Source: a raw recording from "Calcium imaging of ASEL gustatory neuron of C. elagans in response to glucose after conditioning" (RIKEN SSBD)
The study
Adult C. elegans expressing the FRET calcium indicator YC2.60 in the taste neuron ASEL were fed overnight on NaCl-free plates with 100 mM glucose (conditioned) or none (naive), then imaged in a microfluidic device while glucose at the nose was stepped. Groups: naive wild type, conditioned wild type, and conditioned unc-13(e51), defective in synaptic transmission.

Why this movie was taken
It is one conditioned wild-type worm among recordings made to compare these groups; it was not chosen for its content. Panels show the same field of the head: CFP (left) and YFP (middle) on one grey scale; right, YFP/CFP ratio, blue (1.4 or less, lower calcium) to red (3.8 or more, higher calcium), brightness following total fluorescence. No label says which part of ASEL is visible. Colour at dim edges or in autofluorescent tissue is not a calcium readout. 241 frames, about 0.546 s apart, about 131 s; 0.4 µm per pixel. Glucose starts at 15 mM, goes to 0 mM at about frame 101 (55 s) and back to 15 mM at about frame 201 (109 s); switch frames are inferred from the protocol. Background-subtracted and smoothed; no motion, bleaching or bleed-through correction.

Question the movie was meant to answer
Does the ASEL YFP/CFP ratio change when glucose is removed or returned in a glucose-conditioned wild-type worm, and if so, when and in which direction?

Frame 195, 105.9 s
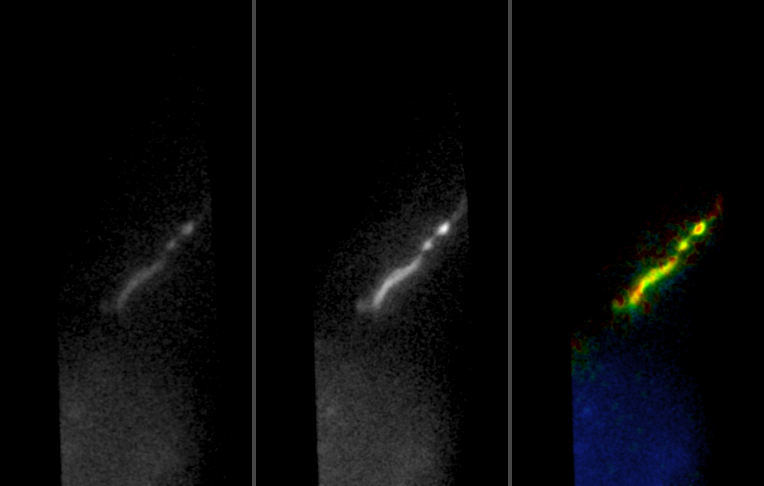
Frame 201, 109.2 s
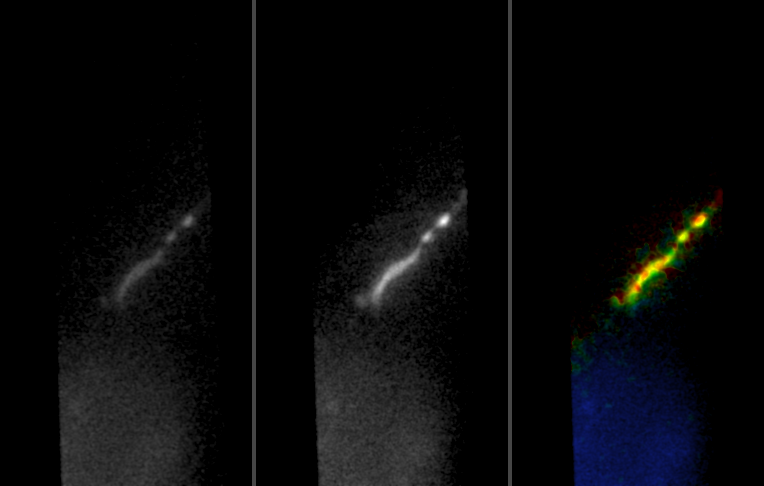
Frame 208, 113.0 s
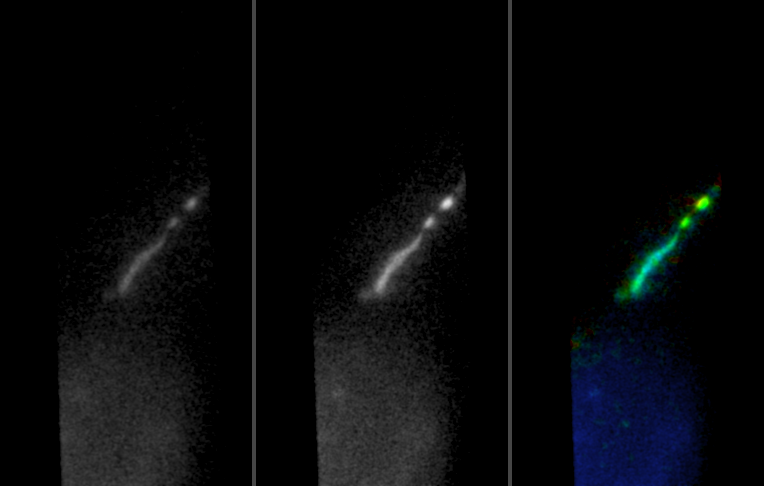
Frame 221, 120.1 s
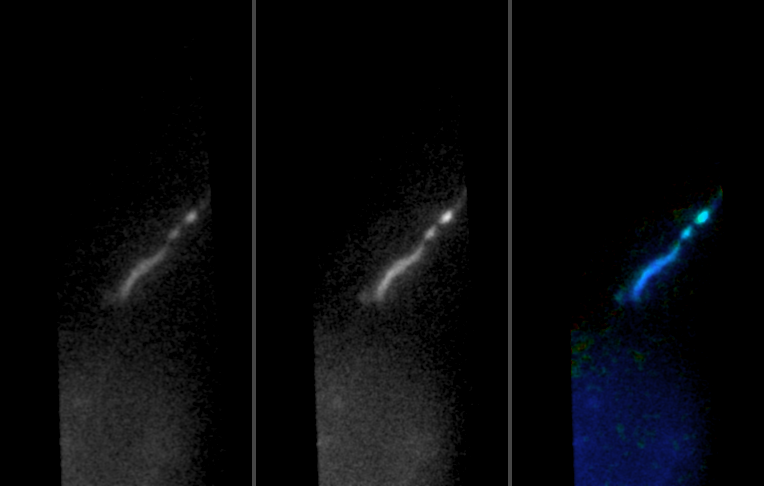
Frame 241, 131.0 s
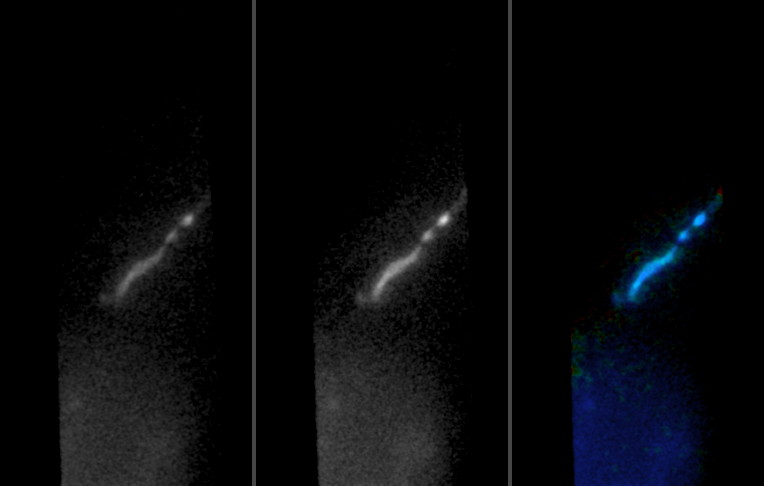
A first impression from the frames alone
Calcium falls in a spatial order after glucose return: stretch first, brightest swelling last. Seen: all segments begin falling by 109.7-110.3 s, but at 113.0 and 115.7 s the stretch is already low while the brightest swelling is still mid-scale or higher, with the small swelling between; they are nearly level only at the end. The brightest swelling also reached the highest ratio during the rise yet moved less in the baseline dips. Inference: slow clearance or strong buffering in the distal bead would give shallow dips and a slow fall. Larger entry into the dendrite toward the cilium could explain the higher peak. Compartment width does not explain it, since the stretch is at least as wide. A sensor closer to saturation in the bead could also delay the apparent fall.

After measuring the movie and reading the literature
Calcium leaves nerve swellings late, but enters together
In this worm's taste neuron calcium rises everywhere together when glucose is removed, but when glucose returns it falls about two to three seconds later in two bead-like swellings than in the neighbouring stretch; this lag was seen in two of the four worms that could be measured, and its cause is untested.

When glucose is taken away, calcium in the ASEL taste neuron goes up; when it returns, calcium goes down. The reader noticed that the fall is uneven. In this worm that is confirmed: the slender stretch loses half its elevated ratio in 2-3.4 s, the small and brightest swellings in 6.0 and 7.1 s. The falls begin together and the swellings then decline more slowly, with time constants of about 9-11 s against 4 s. The two swellings are not securely different from each other (integral times 7.0 and 7.1 s), so the three-step order should be narrowed to swellings after stretch.

The lag is seen in two of four worms that could be measured, and in two of three conditioned wild types. conditionWT_8 repeats it; conditionWT_9, visibly beaded, and one unc-13 worm do not. Two more movies could not be tested. Nothing can be said about conditioning or synaptic release.

The rise is different: all segments reach half in 1.1 s. As a filtered copy of the stretch, the swellings need 0.25-0.5 s of smoothing on the rise but 2.5-4 s on the fall. Because the bead takes different values at the same stretch ratio (2.39 in baseline, 2.79 in the fall), a fixed calibration difference cannot explain it. Position-matched frames and an earlier extension of the worm show no offset, so movement is unlikely. Slow release from trapped indicator is not excluded, and no calibration exists.

I tested whether the lag is a property of the swelling rather than of glucose return, using spontaneous dips before any switch. One dip looked right, but across the baseline the evidence is mixed: weak support in the brightest bead and conditionWT_8, none in the small bead, and the opposite sign in conditionWT_9. I therefore do not claim it.

Slower removal of calcium from some swellings is my leading explanation, about 42%; continuing entry nearer the cilium is close behind, about 32%. The mechanism is untested. Strong buffering alone fits poorly because it should slow the rise. That the beads are dendritic and the stretch includes the cell body is inferred from other worms, not labelled.

The nearest paper, the source study, measured the cell body and reports an average rapid drop; the passages read do not mention segments. Work on ASEL cilium and soma and on dendrite geometry and beads elsewhere makes compartment differences unsurprising. What is left as new is a late fall with a synchronous rise, in some worms.

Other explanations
1) Residual calcium entry nearer the cilium after glucose return (distal gradient): about 32%, raised because the baseline evidence is mixed. FOR: lagging segments lie nose-side; the small bead lags on glucose return but not in baseline; ratio rises distally in other worms. AGAINST: no distal lag in conditionWT_9 or unc-13_7. Necks and distal process are too noisy to decide.
2) Sensor nonlinearity or saturation: about 8%. Different calibration with equal calcium is excluded by hysteresis. Four assumed inversions leave 6.4-7.0 versus 3.8-4.4 s; parameters not measured. A saturated bead would hold and then drop, but falls start together and the plateau (3.31) is below the bead's own peak (3.77).
3) Slow pool of trapped or aggregated indicator: about 10%. FOR: brightest structure lags, rise unaffected. AGAINST: the small bead, no brighter than the far end of the stretch, lags too. Not excluded.
4) Motion, focus, background, field edge or display clipping: about 4%. The worm does extend at frames 204-216; position-matched frames and an earlier extension show no offset and background choice does not matter. Against me: the single channels do not independently prove the lag, since raw YFP of the stretch is distorted by the extension and bead CFP recovers only slightly later than stretch CFP.
5) A second cell beside ASEL: about 4% here (collinear continuous process), higher in conditionWT_8, where the blobs are separate.

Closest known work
NEAREST: PMC10503759 (passages opened): same experiment and same fall on glucose return; averaged cell-body trace only. Left as new: a late fall with synchronous rise in swellings, in 2 of 4 informative worms.
PMC6401061 (opened): ASEL calcium in cilium and cell body for NaCl; EGL-19 in dendrite, axon and soma, TAX-4 in cilium; makes entry throughout the neuron plausible; the text and Fig 4 caption read do not compare decay between swellings and stretch.
PMC7834019 (passages opened): ASER and CLH-1; no segment comparison seen.
PMC4107854 (passages opened): dendrite diameter can affect calcium amplitude and decay; general principle, models and other neurons.
PMC12502544 (passages opened): seizure-induced dendritic beads in mouse with persistently high calcium; pathological beads.
PMC2034355 and PMC6664352: search abstracts only.

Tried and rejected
Static calibration with equal calcium: rejected by hysteresis. Field position: 48 matched frames. Worm extension: earlier event shows no offset. Background: result unchanged with none, half or full. Display clipping: last frame 201. Small-window noise: same-size stretch windows give 3.5-4.8 s. One symmetric low-pass filter: rejected, rise 0.25-0.5 s versus fall 2.5-4 s. General rule for all worms: rejected. My own claim that baseline dips prove a compartment property: withdrawn after a check. Third dim blob in conditionWT_8: 6.2 s, not background-corrected, not used. Naive versus conditioned: not testable with the naive movie opened.
Raw-data processing: wide-field single-plane images, so nearby tissue is mixed in; 8-bit gamma display with background clipped at zero. All segments share this, and it cannot easily delay a fall but spare the rise. No averaging over worms or excerpting was involved; I did not use the heavily smoothed ratio panel for the numbers.

